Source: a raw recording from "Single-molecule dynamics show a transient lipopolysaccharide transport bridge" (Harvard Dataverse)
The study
The authors label one subunit (LptA, B, C, D or E) of the machine that carries lipopolysaccharide (LPS) from the inner to the outer membrane and film single molecules in bacteria, inferred to be live Escherichia coli.

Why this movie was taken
It is one of many recordings comparing labelled LptB, the cytoplasmic ATPase of the inner-membrane complex, with and without an inhibitor of LPS synthesis (LpxC). These cells are inferred from the file name to be treated; compound, dose and duration are unknown for this file. Yellow to white is LptB (tag and dye unknown), by TIRF, which lights only the cell side next to the coverslip. Blue is one inverted phase-contrast still taken about 50 s earlier and repeated in every frame: it cannot show change and may be offset. 150 frames, 0.10 s apart, 0 to 15.2 s, the start of a 51 s recording; no stimulus during it. Spot-rich crop, 30.7 µm wide, 0.080 µm per pixel; smoothed, static background subtracted, fixed contrast (brightest objects saturate), no bleach or drift correction. Spots may vanish by bleaching, blinking or leaving the lit zone; some may be dye on the glass. Brightness and spot counts are not comparable between movies.

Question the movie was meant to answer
Where are LptB spots in treated cells, do they move or stay in place, and how long does each remain visible?

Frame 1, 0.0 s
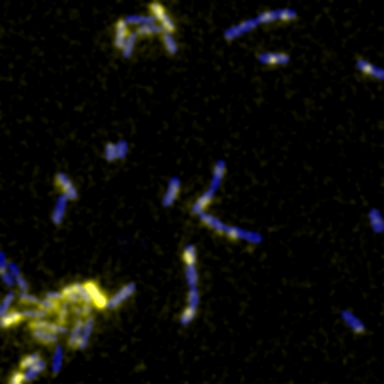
LptB is the motor of the LPS export machine. In E. coli, as known from other work, a pair of LptB subunits sits under LptF and LptG on the cytoplasmic face of the inner membrane and burns ATP to lift LPS out of that membrane. LptC and LptA then pass it across the periplasm to LptD and LptE in the outer membrane. LpxC catalyses the committed step of lipid A synthesis, so inhibiting it should starve the motor of cargo. The movie asks whether LptB then stays in place, as expected if it is held in a bridge anchored to the outer membrane, or wanders as a freer inner-membrane complex.

At this first moment, the isolated rods carry only a few LptB spots each: one near the middle of a short cell, others near the ends or along the length of longer cells or chains. The spots lie on cells rather than the empty glass, which supports cell-associated label. In the clumps LptB signal is denser and spots merge; one rod saturates completely, perhaps from high expression or, if a dye was added, a damaged cell that took up excess. A single frame cannot separate bound from moving molecules, so the isolated cells will be the most informative.

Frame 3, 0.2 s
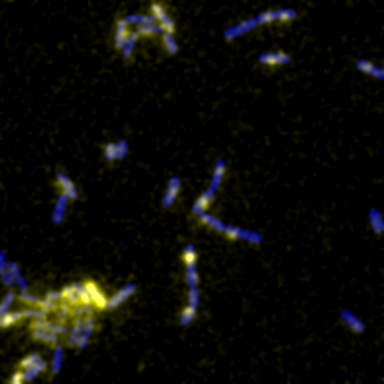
LptB in several isolated cells stays put over these 0.2 s: the spots in the middle of the rod below the uppermost chain, near both ends of the long chain and along the bent chain shift by little more than the flicker. LptB loose in the cytoplasm would be expected to cross a rod and blur within one exposure, so these compact spots fit LptB held at the membrane, probably under LptF and LptG. The interval is too short to tell an anchored bridge from an inner-membrane complex that drifts slowly.

One small, separate rod carries a weak LptB spot at its pole that dims a little and by 0.2 s lies about 0.4 µm farther inward. That could be a complex wandering in the membrane, but the signal is so faint that noise could do the same, and nothing here shows a complex coming apart. Some other rods carry a fainter, spread-out signal, perhaps faster LptB or simply cell autofluorescence. In the dense clump, patches change beside the saturated rod, but single molecules cannot be followed there.

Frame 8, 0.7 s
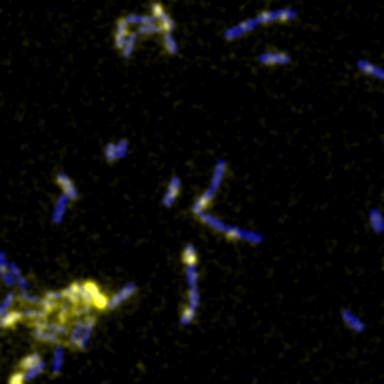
Several LptB spots hold their places for another half second, which begins to favour LptB that is confined rather than roaming the inner membrane. The spots near both ends of the long chain, at the elbow of the bent chain and along its lower arm shift by no more than about 0.1 µm. In other work, single foci of a small model protein in the E. coli inner membrane diffused at 0.05 to 0.4 µm²/s [PMC4276291], enough to wander several tenths of a micrometre in that time. A bridge to the outer membrane would hold LptB this still, but whether bridges survive here is uncertain: in other work, blocking LpxC led to loss of LptA and LptD, as if bridges came apart without cargo [PMC8727689]. Label stuck to the glass or several overlapping molecules could also look similar.

Other LptB signals are brief. The spot on the bent chain's upper arm, near its tip, fades over the first 0.3 s, and the central spot in the rod below the uppermost chain spreads at 0.6 s and is weak by 0.7 s. That spread might mean LptB moved before its signal fell, but one frame cannot separate motion from noise, nor either loss from bleaching or blinking.

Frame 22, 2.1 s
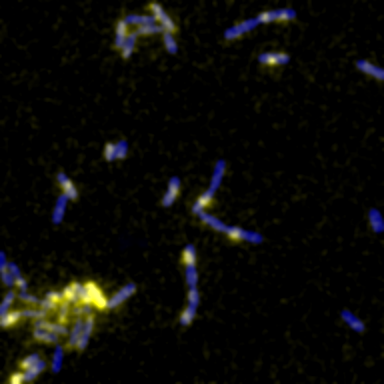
LptB in the isolated cells remains confined for a further 1.4 s, strengthening the case for a held population. The spots at the elbow and lower arm of the bent chain and at the upper end of the long chain all persist, shifting by no more than about 0.2 µm, although a freely diffusing inner-membrane complex would probably have strayed further. LptB held through the periplasmic bridge would explain this, but the movie labels only LptB, so the bridge itself is inferred, and glass-bound dye remains possible.

The central LptB spot in the rod below the uppermost chain is bright again by 1.2 s and still there at 2.1 s, close to its original position. Its dimming at 0.7 s was therefore not simple bleaching of a lone fluorophore. Blinking at a held site is the plainest reading, and it weakens the earlier hint of movement, though a second LptB could have arrived there. In the cell at the right edge, LptB shifts more than the held spots do, roughly 0.2 µm in a second, and its signal weakens by 2.1 s without disappearing. That LptB may be slowly mobile in the membrane.

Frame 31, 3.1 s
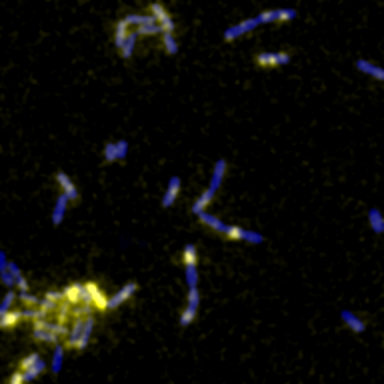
LptB at two sites stays confined through 3.1 s: the spots on the bent chain's lower arm and at the upper end of the long chain remain within about 0.1 µm of their positions a second earlier. Their persistence extends the evidence for a held population, although glass-bound dye is still not excluded.

Not all LptB is so still. In the right-edge cell, the signal that had weakened becomes a compact spot again at 2.6 to 2.7 s, about 0.35 µm nearer the pole, and then fades. A slowly moving complex would do this; a second label switching on nearby could too.

The elbow's LptB spot, steady until about 2.4 s, weakens by 2.7 s and is at about half strength at 3.1 s, broader than a single held spot. Bleaching or blinking of one of several labels, or motion during the exposure, could each explain that, so visible lifetime cannot yet be read as binding time.

In the rod below the uppermost chain, the central LptB spot persists while a second is lit toward one end at 3.0 to 3.1 s, about 0.8 µm away. That suggests a separate molecule arriving or switching back on rather than the central one moving. In the clump, patches beside the saturated rod brighten and dim, so no net change can be assigned there.

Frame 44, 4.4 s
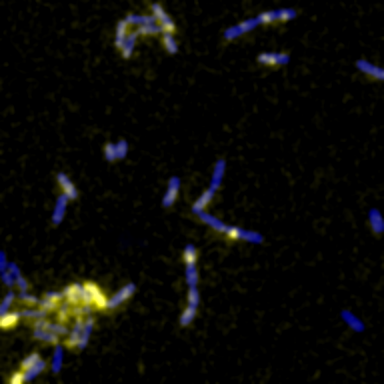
LptB at the steadiest sites stays confined through 4.4 s, on the bent chain's lower arm and near the upper end of the long chain, both within about 0.1 µm of their 3.1 s positions, and at the outer site in the uppermost chain. Having held still for over four seconds, these molecules do not behave like a freely roaming inner-membrane complex. At least some LptB therefore seems to be immobile despite the presumed LpxC block. Surviving bridges could hold it, as could another partner or domain in the envelope, and stuck dye would look the same.

In the rod below the uppermost chain, the extra LptB signal toward one end is gone by 3.3 s but recurs there briefly around 3.9 s and at 4.4 s. Short appearances near one place fit a blinking second label, or LptB visiting that end. The central spot persists, dipping at 4.2 s and partly recovering by 4.4 s, again more like blinking at a fixed place than release.

The elbow's LptB returns: from 3.2 to 3.9 s it is lit again at roughly two thirds of its earlier strength, so the dimming at 3.1 s was not final loss. It is stretched along the arm by 4.4 s, as if the label were moving or more than one were present. The clump still flickers without resolvable single molecules.

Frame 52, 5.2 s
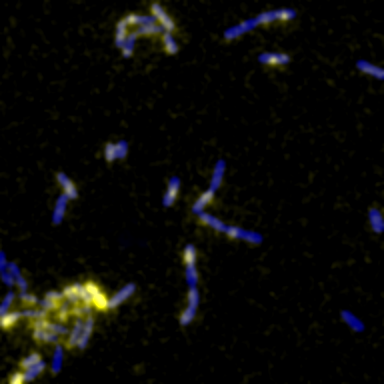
LptB on the bent chain's lower arm loses much of its signal without leaving its site. The spot is bright through 4.6 s, drops by about a third at 4.7 s and remains a weaker spot in the same place at 5.2 s. Bleaching or blinking of one of several labels there is the simplest reading, since no track leads away. Each Lpt complex carries two LptB subunits, so one labelled pair could do this, but so could neighbouring complexes or overlapping dye. LptB near the long chain's upper end and at the outer site in the uppermost chain stays confined.

On the bent chain's upper arm, LptB appears to move. The broad signal near the elbow weakens as its peak shifts up the arm, through an intermediate position at 4.7 s and about 0.4 µm from its starting place by 5.2 s. Motion of this size within a second fits a complex drifting slowly in the inner membrane, though one label going dark beside another switching on could imitate it.

In the rod below the uppermost chain, the central LptB spot never leaves its site. Signal toward one end is strong beside it at 4.5 to 4.6 s and gone by 4.9 s, so the two are separate labels rather than one molecule shuttling.

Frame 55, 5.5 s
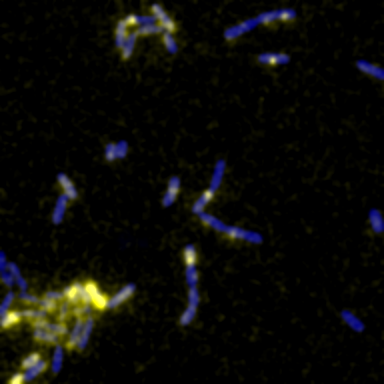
LptB in the rod below the uppermost chain keeps to one place: its central spot stays within about 0.1 µm from 5.2 to 5.5 s, the same site it has occupied since the start. Over five seconds at one position, interrupted only by brief dips, favours a held complex over one that is merely slow or paused.

LptB on the bent chain's upper arm sharpens into a compact spot by 5.5 s, a further 0.3 µm or so from the elbow, while the signal near the elbow fades. The whole shift since 4.1 s is now about 0.6 µm, larger than any jitter of the held spots. Slow movement within the membrane would explain it, although a second label taking over at this place would look much the same. The lower-arm spot persists at its site, so its earlier dimming was only a partial loss. LptB near the long chain's upper end also holds still.

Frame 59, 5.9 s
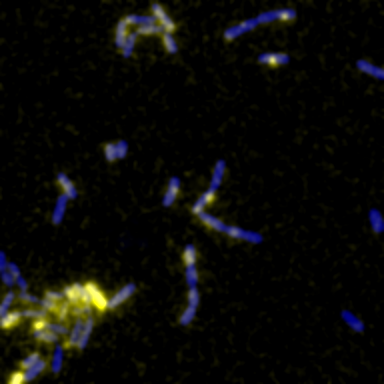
LptB in the rod below the uppermost chain stays confined for another 0.4 s. Its central spot is present throughout and shifts by no more than about 0.1 µm, so with brief dips it has now held its place for nearly six seconds. That favours a tethered complex over a freely diffusing one, though stuck dye still fits.

On the bent chain's upper arm, LptB moves about 0.2 µm back toward the elbow by 5.9 s. Having arrived at this place, it now wavers around it rather than travelling on; a loose tether, a small confining domain or a second nearby label would suit that. LptB on the lower arm and near the long chain's upper end keeps its position but is dimmer by 5.9 s, perhaps through bleaching or blinking of some labels.

In the dense clump, a compact LptB signal brightens sharply at 5.9 s where only a fainter patch lay at 5.7 to 5.8 s. A label switching on or LptB arriving could each explain it, and one bright frame cannot show whether it is held.

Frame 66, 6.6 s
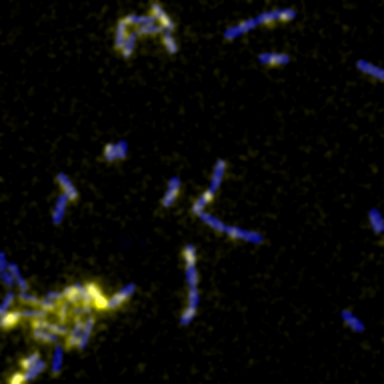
LptB on the bent chain's upper arm now looks confined: its spot persists through 6.6 s and ends within about 0.1 µm of its 5.9 s position. With no further travel, the earlier back-and-forth fits a loose tether or localisation jitter better than free movement. LptB on the lower arm and near the long chain's upper end also keeps its place.

In the rod below the uppermost chain, central LptB dims around 6.3 to 6.4 s, brightens at 6.5 s and weakens again at 6.6 s, all at one site. Such recovery suggests a blinking label on held LptB, although exchange of molecules at the site is possible.

The clump's newly bright LptB signal fades in place and is gone by 6.3 s. It was therefore brief and gives no evidence of lasting anchorage; bleaching, blinking or release could each end it. In the rod beside the saturated one, diffuse signal briefly concentrates toward the outer half at 6.4 s, then lies nearer the middle, perhaps mobile LptB, but no clear track links these positions.

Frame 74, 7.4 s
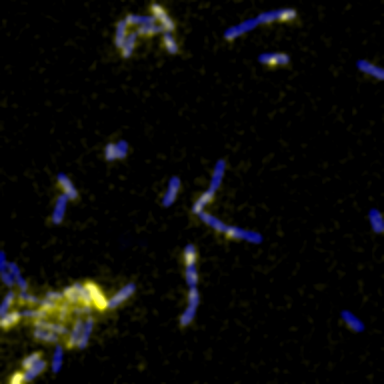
LptB in the rod below the uppermost chain again returns to one site. Its central spot weakens around 7.0 to 7.1 s, then is bright at 7.3 and 7.4 s within about 0.1 µm of where it was. Repeated recovery there makes a blinking label on held LptB more likely than a passing molecule, though exchange at the site or stuck dye remains possible. LptB near the long chain's upper end also holds still, and the lower-arm spot persists, displaced by about 0.2 µm, no more than a loose tether or localisation noise would allow.

On the bent chain's upper arm, the compact LptB spot fades over 6.7 to 7.0 s, leaving diffuse signal between its site and the elbow by 7.4 s. Bleaching or blinking would explain the loss, while the diffuse remainder leaves release into faster motion open. LptB at the long chain's lower end also weakens, with no track leading away.

In the saturated rod, signal at one end dims and recovers, too crowded to reveal single-molecule behaviour.

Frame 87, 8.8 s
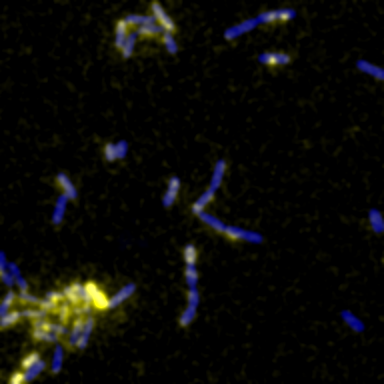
LptB in the rod below the uppermost chain remains confined: its central spot dims briefly around 7.7 s, then stays bright from 8.2 to 8.8 s within about 0.1 µm of its 7.4 s position. It has occupied this one site, apart from short dips, since the recording began, which further weakens the idea of a freely diffusing complex, though stuck dye still fits. LptB near the long chain's upper end also holds its place. The lower-arm spot nearly disappears at 8.2 s and partly recovers there, most simply blinking on held LptB.

On the bent chain's upper arm, a compact spot flashes at 8.4 s and the diffuse signal then thins out, leaving a weak spot at the elbow by 8.8 s; no track shows whether LptB moved there.

In the uppermost chain, an inner LptB spot strengthens from about 8.2 s and is clear at 8.8 s, about 1.1 µm from the persistent one near the end. LptB was also lit along this stretch for the first five seconds before fading, but about 0.3 µm farther in. The new spot could be that LptB displaced after a dark spell, or another molecule. In the clump, a compact signal appears by 8.2 s and stays put for 0.6 s, suggesting confinement, although crowding prevents assigning it to one complex.

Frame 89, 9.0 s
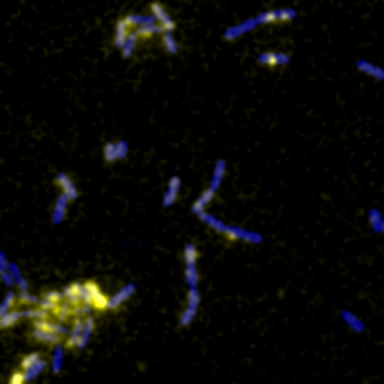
LptB in the uppermost chain occupies two separate sites over these 0.2 s. The inner spot dims at 8.9 s and sharpens again at 9.0 s in the same place, while the outer one stays put. Both are visible together, so this is not one molecule shuttling between them. The inner spot's recovery fits blinking on held LptB, though it has been watched too briefly to call it anchored.

Central LptB in the rod below does not shift measurably, and the lower-arm spot weakens and returns at its site. Both extend the confined behaviour without excluding dye on the glass.

One end of the saturated rod dims by 9.0 s while a neighbouring patch in the clump brightens. That could be independent fluctuation of many labels, and crowding prevents reading it as LptB passing from one cell region to another.

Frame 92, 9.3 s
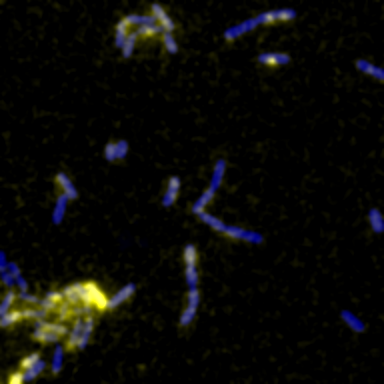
LptB on the bent chain's lower arm loses its compact signal again, fading stepwise from 9.0 s to a faint trace by 9.3 s, with no track leading away. Because this site went nearly dark at 8.2 s and then recovered, another blink is the simplest reading, though bleaching or release cannot be excluded until signal does or does not return.

The other confined LptB holds. Both sites in the uppermost chain remain lit together, so the inner one has now kept its place for about 0.5 s, and the central spot in the rod below shifts by no more than about 0.1 µm. LptB near the long chain's upper end also stays put.

The saturated rod's dimmed end is bright again at 9.1 s, weaker at 9.2 s and partly recovered at 9.3 s. Such quick reversals fit blinking or mobile label inside that cell, and give no sign of lasting LptB loss.

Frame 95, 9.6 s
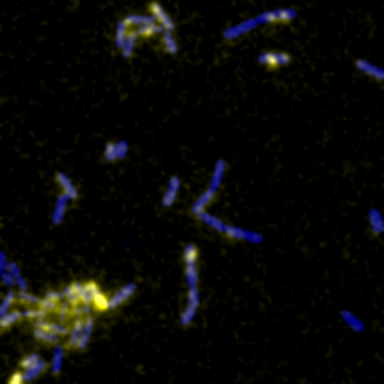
LptB in the rod below the uppermost chain now shows at two places. The central spot stays within about 0.1 µm, while a weaker signal emerges toward one end at 9.5 s and is distinct at 9.6 s, roughly 1 µm away. Because both are lit together, this is probably a second LptB switching on or arriving rather than the central one leaving. Two frames cannot show whether it is held.

The other confined LptB, at both sites in the uppermost chain and near the long chain's upper end, stays put. The lower-arm site shows only a weak signal by 9.6 s, hinting at recovery without settling whether that LptB blinked or was lost.

In the clump, a broad patch sharpens into a compact LptB spot at 9.4 s that holds through 9.6 s, too briefly to call anchored. Half of the saturated rod dims at 9.6 s, another fluctuation that crowding leaves unassignable.

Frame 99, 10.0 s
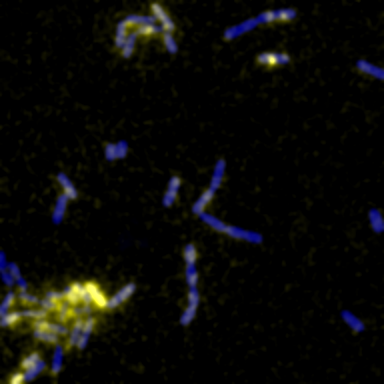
LptB near the long chain's upper end continues a slow loss of signal in place. Its spot has fallen stage by stage since the start and now drops by about a third, from 9.6 to 10.0 s, leaving a weaker, broader signal. It was always broader than the single spots elsewhere, so it probably holds several labels close together, which bleach or blink in turn. Nothing is seen leaving. Release of one molecule into faster motion remains possible, and dye stuck to the glass would fade the same way.

Central LptB in the rod below the uppermost chain holds within about 0.1 µm. The second signal toward one end lasts through 9.9 s and then weakens, while the opposite end brightens around 10.0 s. These could be separate brief LptB molecules or one mobile one, but no path joins them. Both sites in the uppermost chain persist, and the lower-arm spot flickers back at 9.7 s before fading, again favouring a blink over its earlier loss.

The saturated rod's dim half recovers by 9.8 s, so that loss was transient.

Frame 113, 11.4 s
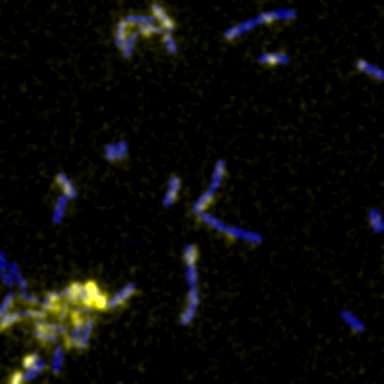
LptB at the outer site in the uppermost chain goes dark in a single step while its neighbour stays lit. The outer spot, held within about 0.1 µm since the start, is bright at 10.9 s, gone at 11.0 s and does not return by 11.4 s. A one-frame loss is typical of one label bleaching or switching off, though abrupt release cannot be excluded.

The inner LptB spot behaves differently. It persists, but between about 10.7 and 11.4 s it shifts roughly 0.3 µm along the chain, away from the outer site. Two spots barely a micrometre apart, one fixed and one wandering, cannot both be moved by the stage, so some LptB here is slowly mobile, or neighbouring labels take turns.

Central LptB in the rod below dims at 10.9 s and recovers at the same site by 11.2 s, now over 11 s at one place. The flanking signals are gone by 11.4 s, so they were transient. Near the long chain's upper end, LptB is compact again at 11.2 s and weaker at 11.4 s, more like a blink than final loss, although a new arrival is possible.

At the pole of the right-edge cell, LptB strengthens to a compact spot by 11.4 s, close to where LptB was last seen in that cell at 2.7 s.

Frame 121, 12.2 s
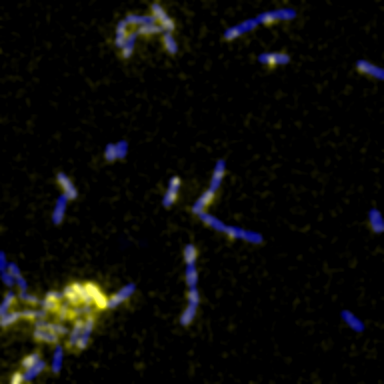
LptB on the bent chain's lower arm is visible again as a compact spot within about 0.2 µm of its old site, lit from about 11.5 s and still there at 12.2 s. The fade at 9.3 s was therefore probably another blink rather than final loss, though a new molecule could have reached the same place. In the rod below the uppermost chain, central LptB stays within about 0.1 µm, now about 12 s at one site. The inner LptB in the uppermost chain is still lit and, after its shift, stays near its new position. Glass-bound dye could still mimic the fixed spot, but hardly one that has shifted.

In the short rod beside the bent chain, LptB shows at two places by 12.2 s, near one pole and toward the other end, about 1.1 µm apart. Lit together, they are probably separate molecules switching on or arriving, too recent to call held.

LptB at the pole of the right-edge cell keeps its place until about 12.1 s, then weakens. At the long chain's upper end the signal dims and spreads, with no track leading away from either site.

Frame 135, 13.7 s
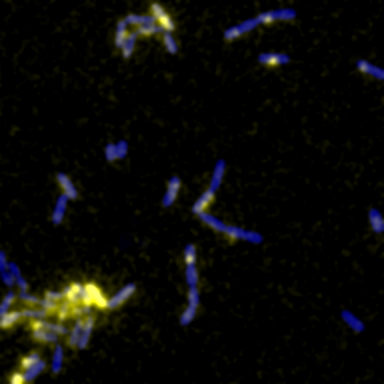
LptB near the long chain's upper end lights up again, compact around 13.0 s and again at 13.7 s. The later spot lies about 0.3 µm from the earlier one, which fits two neighbouring labels blinking in turn, or one that has moved slightly. Central LptB in the rod below the uppermost chain has now kept one place for nearly 14 s. The inner LptB in the uppermost chain stays visible but wanders by about 0.2 µm over the interval, so it is confined loosely rather than fixed.

In the short rod beside the bent chain, LptB signal alternates between the two places and is diffuse and weak by 13.5 to 13.7 s, so neither shows lasting confinement. Blinking, motion and departure all fit. On the bent chain's upper arm, signal strengthens toward the elbow without a clear track.

In the upper clump's outermost rod, LptB brightens first mid-cell, then also nearer one end at 13.3 to 13.5 s, then mid-cell again. Overlap at both places suggests two blinking sites rather than one shuttling molecule.

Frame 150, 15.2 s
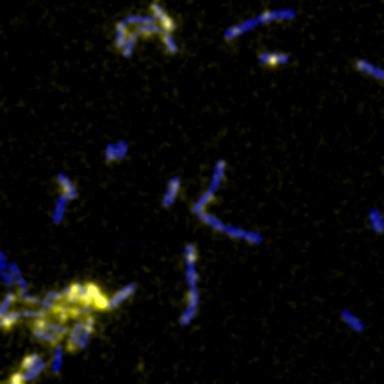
LptB in the rod below the uppermost chain dims and brightens at one site: its central spot weakens over 14.2 to 14.7 s, then is bright again at 15.2 s within about 0.1 µm of its old place. It has been there, with short dips, for the whole 15 s, best explained by blinking label on held LptB, although exchange or stuck dye remains possible. The uppermost chain's inner LptB also persists, but shifts about 0.2 µm one way by 14.4 s and 0.3 µm back by 15.2 s, as a loosely confined complex might.

Elsewhere LptB loses signal. The bent chain's lower-arm spot fades out. On the upper arm, signal peaks near the elbow at 13.9 s and drops, and the weak remainder lies about 0.6 µm up the arm, where LptB sat at 5.5 s; movement between the two places or alternate blinking would both fit. The long chain's upper end keeps a dimmer spot.

Some LptB thus stays fixed in these presumably treated cells while some wanders slowly. Surviving bridges could hold the fixed molecules, but in other work LpxC inhibition led to loss of LptA and LptD [PMC8727689], so that remains a guess. Visible times give no binding lifetimes.

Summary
LptB is the ATPase that powers LPS export. As known from other work, it sits beneath LptF and LptG at the inner membrane, and a periplasmic bridge through LptA carries LPS to the outer membrane. Blocking LpxC should starve this machine of cargo; in other work it led to degradation of LptA and LptD, as if bridges came apart [PMC8727689].

In these presumably treated cells, LptB shows two behaviours. Some is fixed. In the rod below the uppermost chain one central site is lit from 0 to 15.2 s with only brief dips. The outer site in the uppermost chain holds until it goes dark in one step at 11.0 s. The bent chain's lower arm holds a spot that loses part of its signal at 4.7 s, flickers back at times and is gone by the end. The broad spot near the long chain's upper end, probably several labels, fades in stages but is still present at 15.2 s. Other LptB wanders by a few tenths of a micrometre: the inner spot of the uppermost chain, the spot in the right-edge cell before 2.8 s, and probably the signal that shifts about 0.6 µm up the bent chain's upper arm between 4.1 and 5.5 s. Fainter, diffuse signal may be faster LptB or autofluorescence. What holds the fixed molecules was not imaged.

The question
The movie answers partly. LptB spots lie over cells, at poles, mid-cell and along chains. The best-resolved ones stay in place: the central spot below the uppermost chain and the outer spot in the uppermost chain shift by about 0.05 µm over a second, no more than they do between frames. The inner spot beside it shifts by about 0.16 µm in a second, slower than a model inner-membrane protein at 0.05 to 0.4 µm²/s [PMC4276291]. Visible times range from a few tenths of a second to the whole 15 s, and they are not binding lifetimes, because bleaching, blinking, exchange and release are unresolved. Glass-bound dye is unlikely to explain most spots, since the empty glass carries almost none that persist. Untreated recordings from this dataset also contain many LptB spots that stay in place for most of 15 s, so immobility is not itself an effect of the inhibitor. One movie cannot show whether treatment changes how much LptB is held.

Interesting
1. Fixed and wandering LptB sit about a micrometre apart in the uppermost chain: the outer spot stays within about 0.1 µm for 11 s while the inner one moves back and forth by up to about 0.4 µm. The difference is clear and is not stage drift. The cause is not: bridged against unbridged complexes, different confining domains, or labels blinking in turn. The inner-membrane protein TonB is itself confined to a region about 0.27 µm in radius [PMC5147803], so loose confinement needs no bridge. Two-colour imaging with LptD or LptA would test it.

2. LptB signal differs strongly between cells. One clumped rod stays very bright, while the rod just below that clump stays almost dark. An untreated recording also contains one saturated cell, so the inhibitor need not be the cause. Expression, permeability or damage could differ; a viability stain and a constitutive expression reporter would test this.

3. LptB's most persistent site lies within about 0.1 µm of mid-cell in the rod below the uppermost chain. In other work, new LPS reaches the E. coli surface along the cell cylinder and at the division site but not at old poles [PMC11898776], so a division-site complex is possible. This is a weak guess from one cell. The spot's apparent place at the cell edge matches a roughly 0.15 µm offset of the still shared by other nearby cells. Mapping many spots against FtsZ, with dye-only controls, would test it.

